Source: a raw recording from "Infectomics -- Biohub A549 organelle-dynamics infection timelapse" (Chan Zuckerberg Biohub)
The recording: live A549 human lung adenocarcinoma cells given dengue virus at MOI 5, filmed on Mantis, a label-free and light-sheet microscope. Left panel: fluorescence, green = TOMM20 (mitochondria), magenta = pAL40 (viral infection reporter). The record does not describe pAL40's design; from general knowledge, flavivirus sensors of this kind are anchored in the endoplasmic reticulum and move into the nucleus once the viral protease cuts them. Right panel: label-free phase of the same field, one plane. There are 67 frames, 30 min apart, from 4 h to 37 h after infection (taking the archive's 'hours post perturbation' as the first frame). Scale 0.227 µm per pixel. Fluorescence is a projection that may not span the cells' whole depth, shown with gamma 0.7; the brightest parts can saturate. Bleaching, drift and focus were not corrected.

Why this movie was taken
It is one of 45 dengue fields (five wells), with 9 uninfected control fields (one well), collected to follow organelles during infection. Nobody chose it for what it shows. Fields of one well can overlap, so they are not independent replicates.

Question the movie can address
Do the reporter's location and brightness, the mitochondria and the cells' shape, number or condition change over the recording, and if so when and in which cells?

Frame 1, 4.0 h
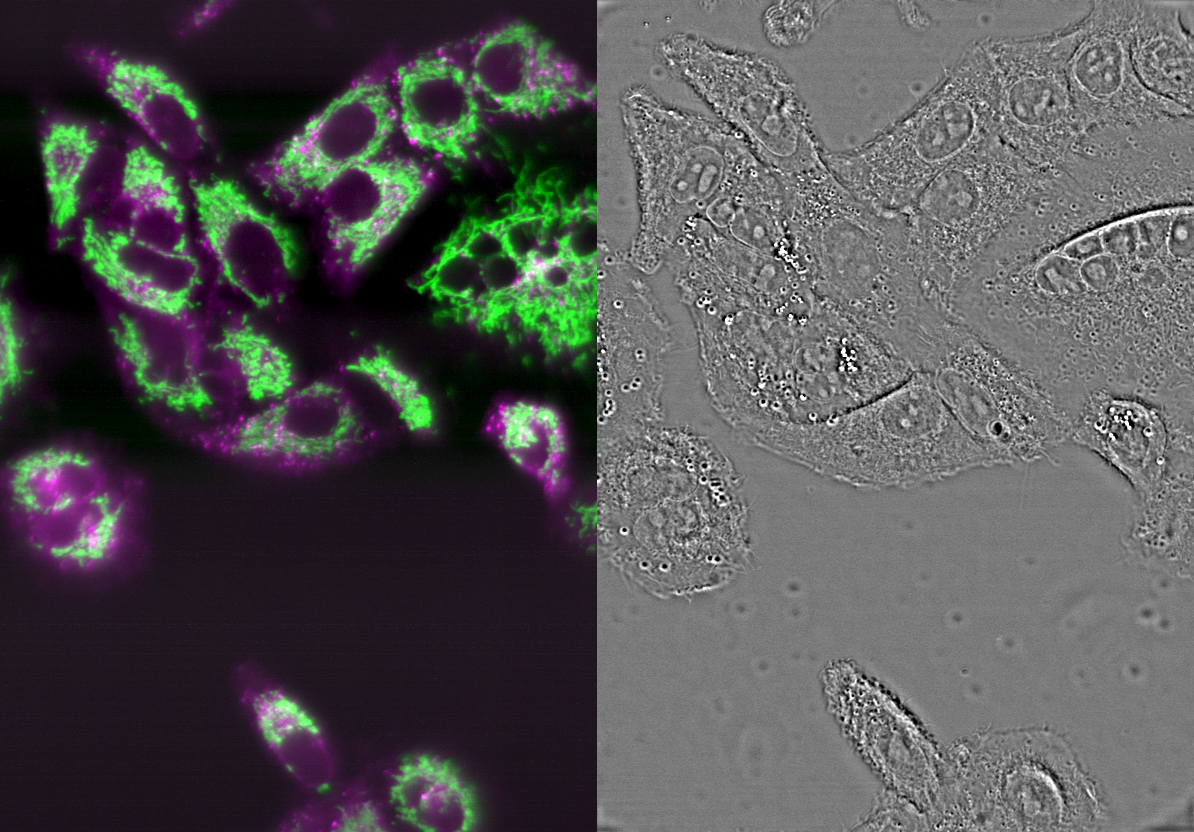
These A549 lung epithelial cells have been exposed to enough dengue virus to infect most of them if entry is efficient. From other work, dengue enters by endocytosis, its RNA is translated on the ER into one polyprotein, and the viral NS2B-NS3 protease helps cut it up while replication compartments form in ER membrane. If pAL40 works as similar sensors do, that protease would free it to enter the nucleus. TOMM20, an import receptor on the outer mitochondrial membrane, shows whether the mitochondrial network lengthens, fragments or collapses; in other cells dengue has been reported to do either of the first two.

At 4 h, little viral protease is expected, and no nucleus is clearly enriched in pAL40. The sensor lies in cytoplasmic puncta and a diffuse haze, with only weak nuclear signal, a baseline against which later change must be judged. Most cells are spread and attached, with intact nuclei and nucleoli and dense mitochondrial networks around the nucleus. They already differ: a giant cell has several nuclei or nuclear lobes, long peripheral mitochondria and pAL40 mainly in a central cluster, while some neighbours hold refractile droplets or vesicles, probably lipid. A few compact cells may be stressed or merely poorly spread. None of this yet identifies an infected cell.

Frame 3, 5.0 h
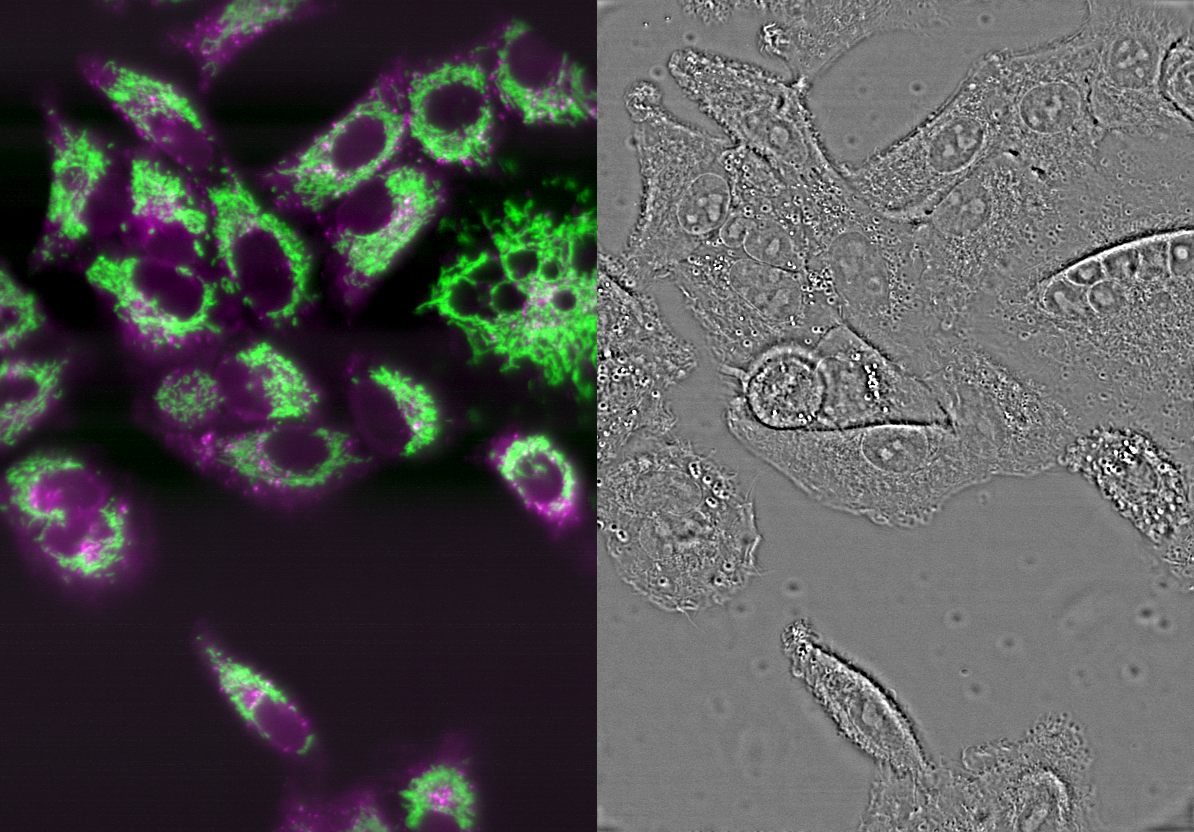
One cell in the lower part of the cluster has probably entered mitosis. It was flat at 4.5 h, with mitochondria around a clear nuclear space. By 5 h it is a sphere with fine retraction fibres still holding the substrate, and TOMM20 shows short, scattered mitochondria with no obvious nuclear void. In other cells, CDK1 drives such rounding and activates Drp1 to fragment mitochondria, helping share them between daughters. Early death could also round a cell, but no blebbing is evident; division or continued shrinkage would decide.

Another cell, partly outside the field beside the cluster, was round with radiating fibres at 4.5 h; two spread mitochondrial masses now occupy that area, perhaps its daughters, though cells moving into view could explain them. These changes therefore look like cell cycling rather than viral damage.

Elsewhere, cells crawl and reshape with mitochondrial networks largely intact, and pAL40 remains punctate and cytoplasmic without new nuclear enrichment, so viral protease activity is not yet detectable.

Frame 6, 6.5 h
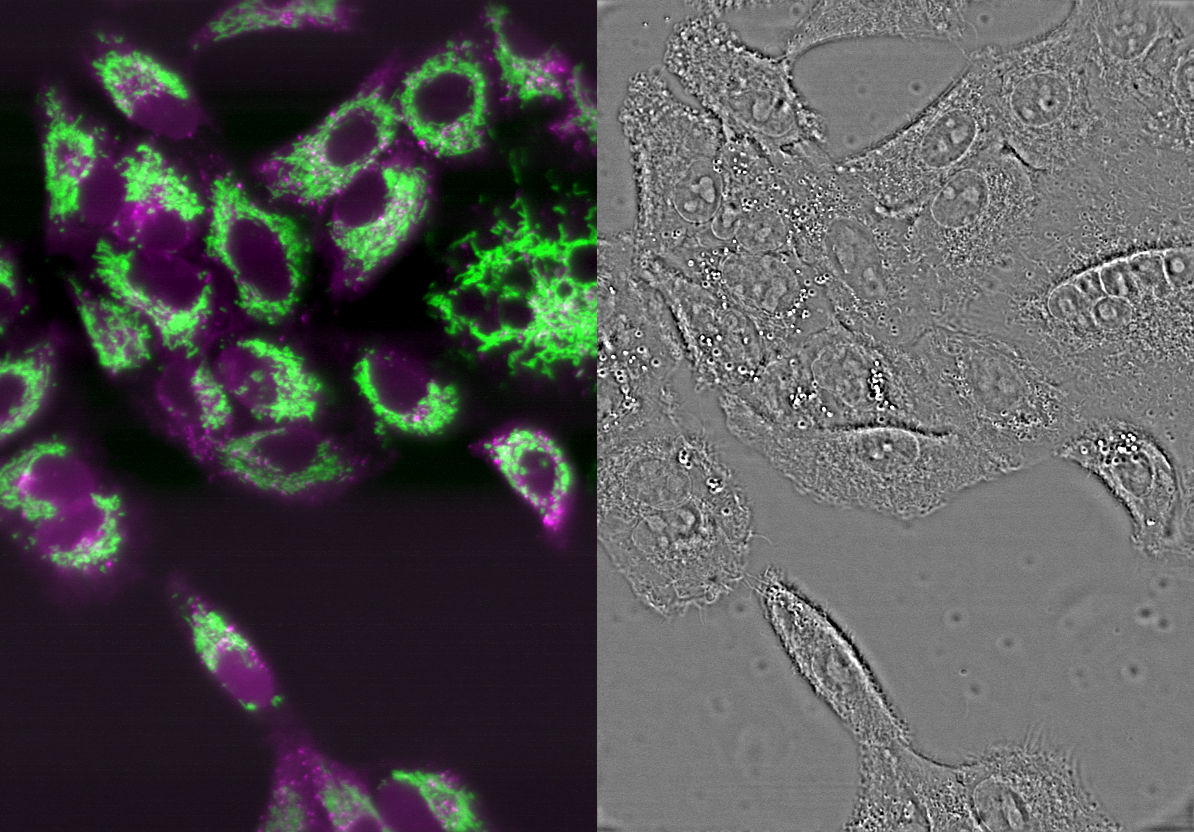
The rounded cell completed mitosis, which settles the earlier question in favour of division over death. By 5.5 h it had become two blebbing lobes. Such blebs are common in late cytokinesis, when cortical tension is relieved at the poles, and no shrinkage followed. At 6 h two small daughters each had TOMM20-labelled mitochondria around a clear nuclear space, so nuclei had probably re-formed. By 6.5 h both had flattened and moved apart, and the outer daughter had longer mitochondria, consistent with Drp1 activity falling and fusion resuming after mitosis. Whether this cell carries virus is unknown, but nothing blocked its division.

The compact, droplet-filled cell at the cluster's edge stretched into a tapered, attached shape, so its earlier appearance was not early death.

pAL40 shows a diffuse nuclear haze in several cells, slightly clearer in the isolated spindle-shaped one. Similar haze was present at 5 h, and changes in cell thickness could alter it, so this is not yet convincing evidence of protease cleavage. Elsewhere, mitochondrial networks remain largely intact.

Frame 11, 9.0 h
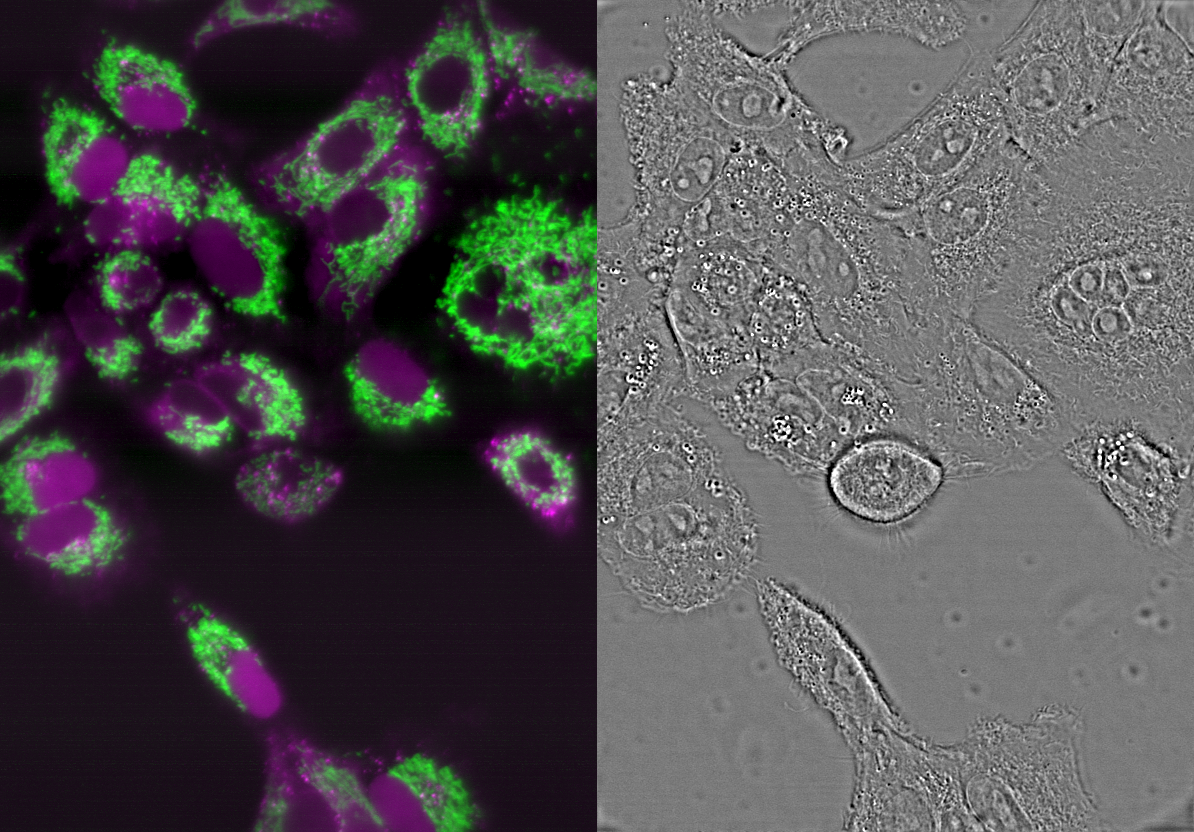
Several cells now probably contain enough active viral protease to cut pAL40 and send it into the nucleus. From about 7.5 h the reporter has filled the nuclei of the spindle-shaped cell, two cells at the cluster's outer edge, the neighbouring pair or binucleate cell and two cells nearer the giant cell. The timing fits a similar ER-anchored sensor, which began moving into nuclei about 8 h after dengue infection and did not move in uninfected cells (PMC9640912). Three uninfected fields of this experiment show no such filling at this time, which argues against reporter drift. These cells also stay spread, so rounding and thickening cannot explain it. Entry is uneven: nuclei in the giant cell, the compact droplet-filled cell and several upper cells remain dim, perhaps because infection began later or failed.

Reporter-positive cells keep dense mitochondria. One cell's perinuclear ring became a one-sided crescent, but dim-nucleus cells show crescents too.

Cell cycling continues: a cell whose nucleus was as dim as those of the upper cells rounded at 8.5 h, with pAL40 excluded from a dark central plate, probably its chromosomes, and has left two small daughters. The moderately positive cell at the cluster's lower margin has rounded on retraction fibres, with scattered mitochondria and no nuclear void, probably entering mitosis.

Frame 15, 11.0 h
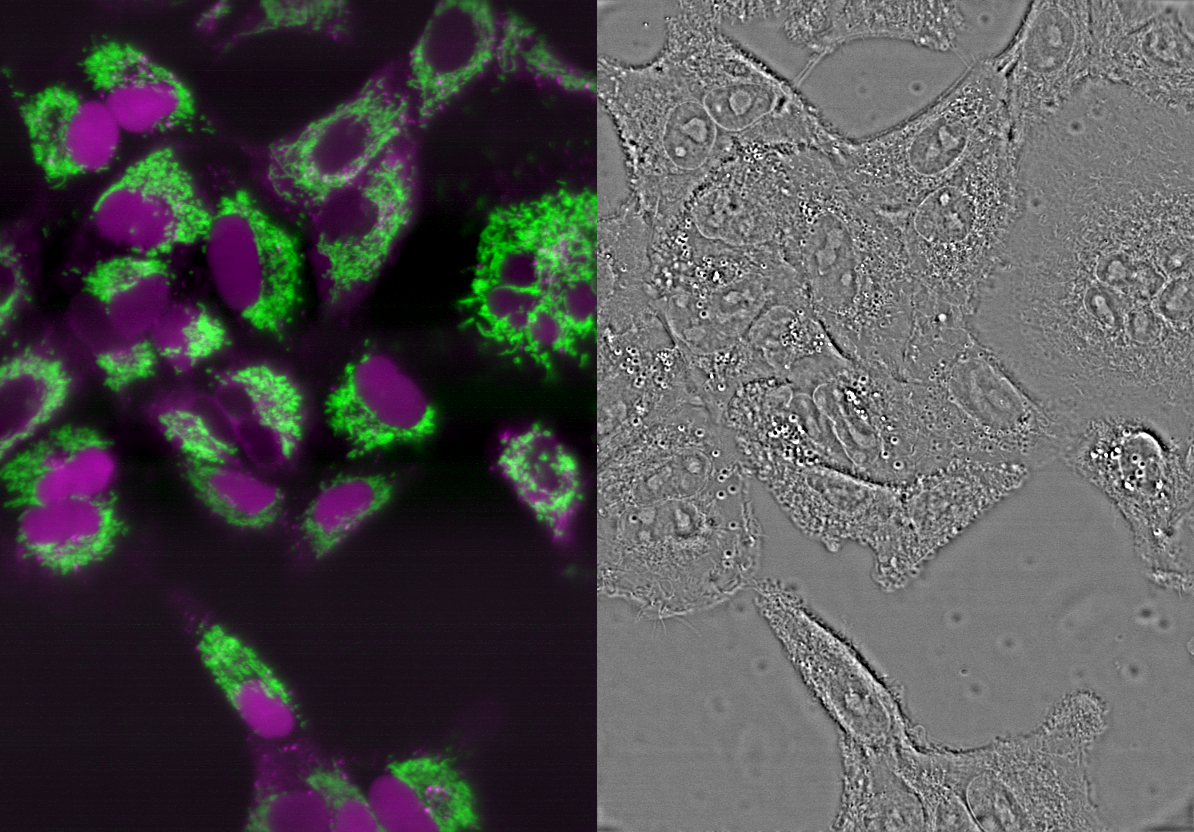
The cell rounded at 9 h divided, and both daughters probably inherited cleaved pAL40 that their new nuclei took back in. At 9.5 h two small spheres held short mitochondria and diffuse or punctate reporter. By 10 h both had flattened and their nuclei were already enriched, then brightened further by 11 h as the cells spread. Such rapid entry fits a pool cut before or during division, with new cleavage perhaps adding to it. Infection, if that is what the reporter shows, therefore did not prevent cytokinesis.

The pair born at 9 h behaves differently. Its mother's nucleus was dim, one daughter is still only weakly filled at 11 h, and the other has climbed gradually to about twice its 9 h level. Such a slow rise after mitosis is better explained by new cleavage in the daughters than by an inherited pool.

Elsewhere, the positive cells remain attached with dense mitochondria, and an upper-left cell's nucleus has brightened. The giant cell, the upper-right neighbours and the compact droplet-filled cell still have dim nuclei. In a droplet-laden pair with elongated nuclei, pAL40 traces thin nuclear borders around dim interiors, as uncut sensor in the nuclear envelope, which is continuous with the ER, would probably do.

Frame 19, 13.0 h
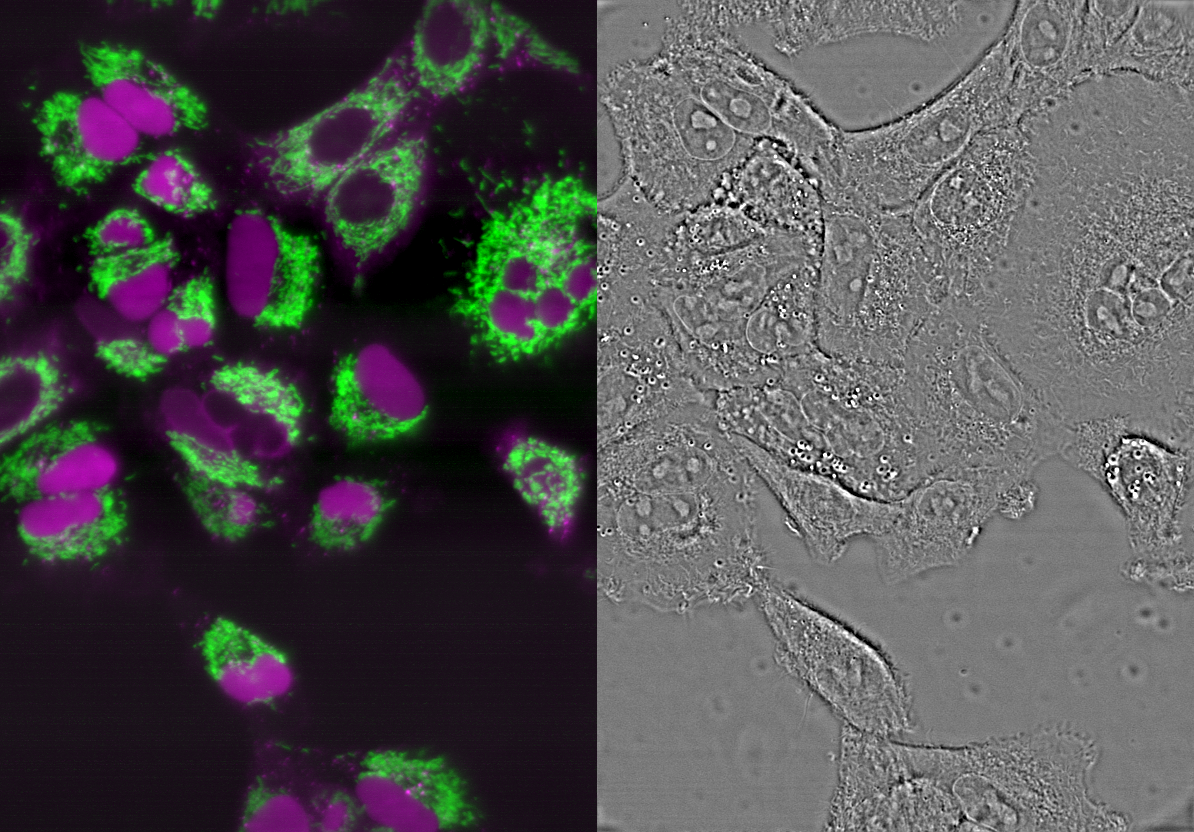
A second cell with nuclear pAL40 has divided, so nuclear pAL40, and infection if that is what it marks, does not stop A549 cells from cycling. This upper-left cell was flat at 11.5 h and rounded on retraction fibres by 12 h as its nuclear pAL40 dimmed. At 12.5 h it was a sphere with short, scattered mitochondria and no bright nucleus, as expected once the envelope opens and the freed reporter spreads through the cytoplasm. By 13 h two small cells lay there, both with pAL40 back in the nucleus. That return within about half an hour again favours re-import of an already cut pool.

The daughters of the dim cell that divided at 8.5 h, by contrast, have needed about three hours to fill. Their nuclei are now as bright as those of many positive cells, so cleavage probably became substantial only after their birth.

The giant cell's nuclear lobes now hold slightly more pAL40, perhaps the start of late cleavage, but this is still weak. The upper-right cells and compact droplet-filled cell remain dim, and the elongated pair still shows reporter at its nuclear borders. The spindle-shaped cell has withdrawn its long tail and broadened, probably through ordinary migration, since it remains attached. Reporter-positive cells keep dense mitochondria, often to one side of the nucleus, with no general collapse.

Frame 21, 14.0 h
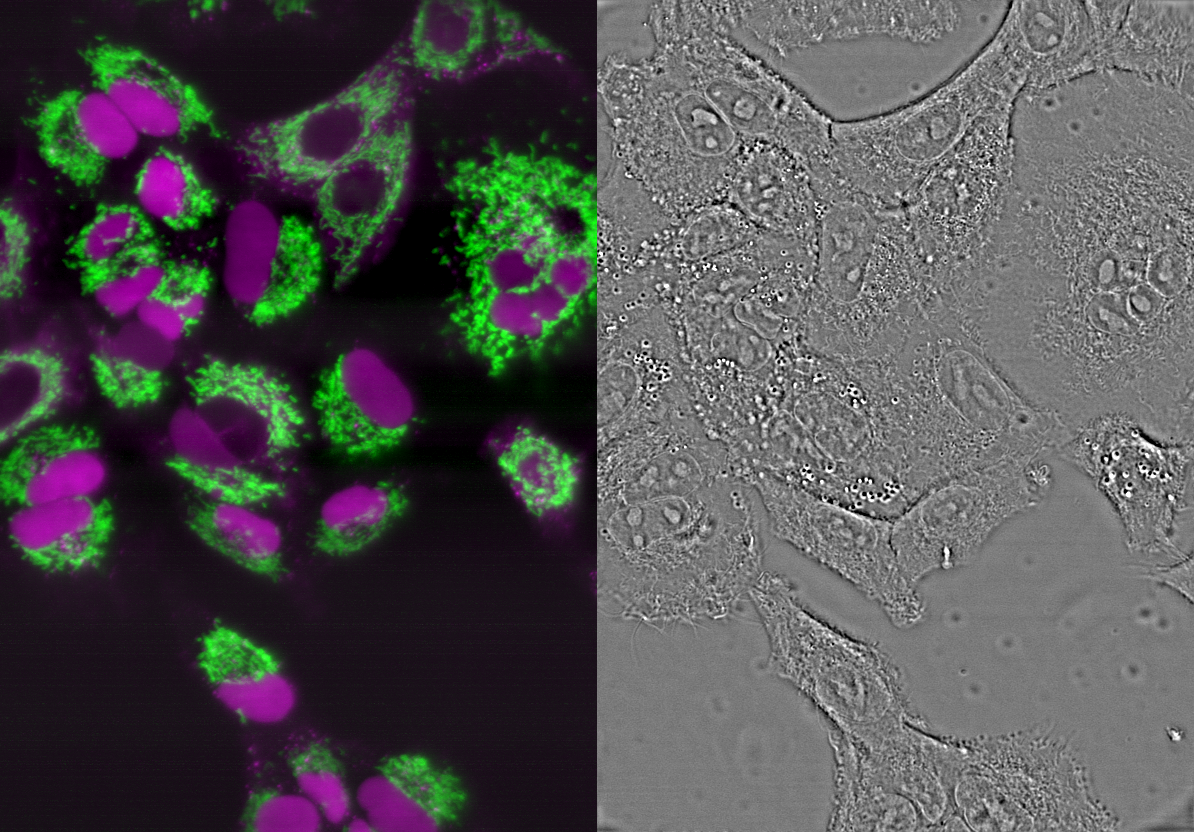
Infected cells probably continue to cut pAL40, each at its own pace. In the droplet-laden pair, one nucleus now holds clearly more reporter while its partner stays dim with a faint border. Nuclei sharing one cytoplasm should fill together, so these are probably two cells at different stages of infection.

The left-hand small cell at the cluster's lower margin looks newly filled, but much of that is exposure. Its nucleus already held reporter at 11 h, soon after its birth, and mitochondria then lay over it from 12 to 13.5 h, making it patchy. At 14 h the nucleus is clear of them again, and about half brighter than at 11 h, so some fresh cleavage has probably been added to the inherited pool.

The daughters born at 13 h have re-spread: their refractile edges faded, nucleoli reappeared, and pAL40 fills their nuclei more evenly, as expected on return to interphase.

The giant cell's lobes remain intermediate, and the upper-right cells stay dim. The latter keep thread-like mitochondria around the nucleus, whereas many positive cells hold denser, shorter-looking mitochondria on one side. Infection could cause that difference, but so could cell shape or crowding. No cell is visibly dying.

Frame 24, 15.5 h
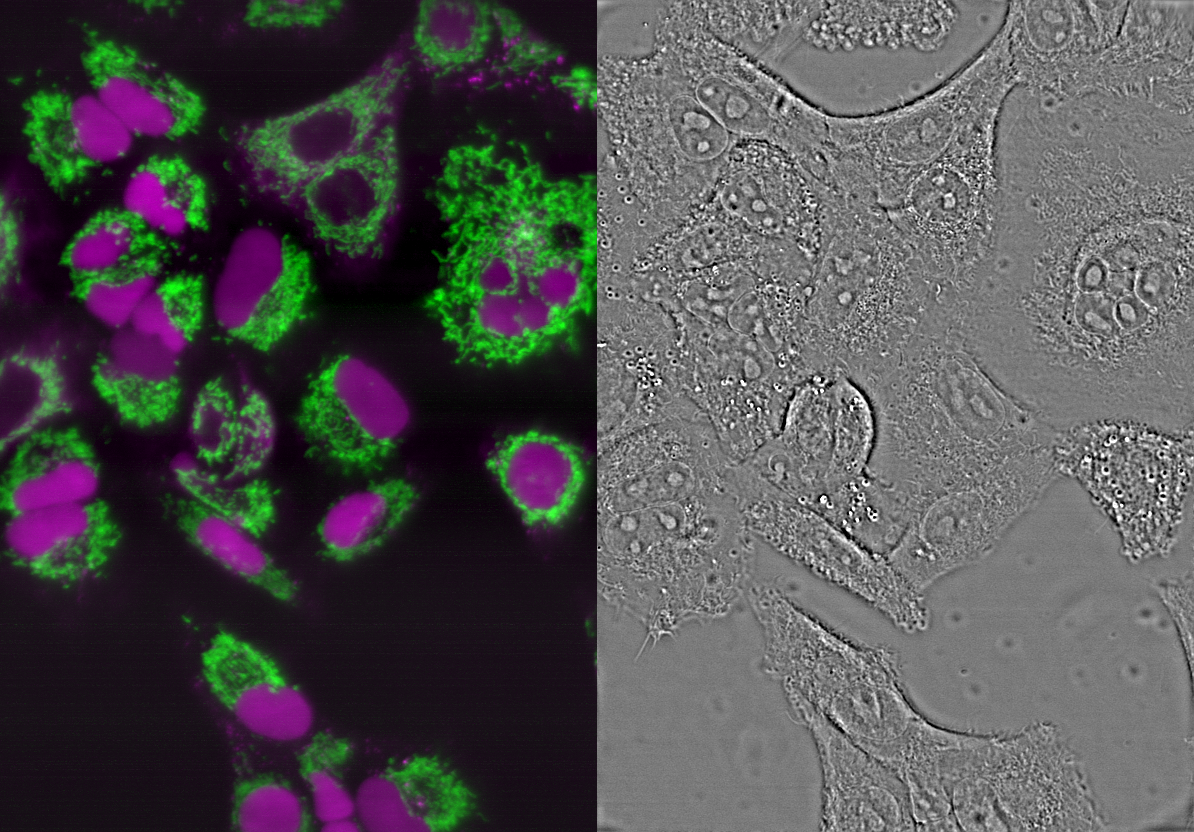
The dim cell of the droplet-laden pair has divided, confirming that the pair was two cells and giving a useful comparison for pAL40. It was flat at 14.5 h, a sphere with scattered mitochondria at 15 h, and two closely apposed daughters by 15.5 h. TOMM20 already surrounds a clear space in at least one daughter, but no bright pAL40 fills it. The daughters of bright cells showed nuclear pAL40 at a similarly early stage, so mitosis alone does not seem to load the nucleus; a previously cut pool explains those better.

The compact droplet-filled cell has probably begun substantial cleavage late. Its patchy nuclear signal rose by 15 h and filled a round nucleus by 15.5 h. The cell also broadened and its mitochondria cleared into a ring, so less overlap may exaggerate the gain.

The giant cell's lobes remain intermediate and the upper-right pair dim. A cell at the upper margin has developed a knobbly surface, perhaps blebbing, but its fate is unclear.

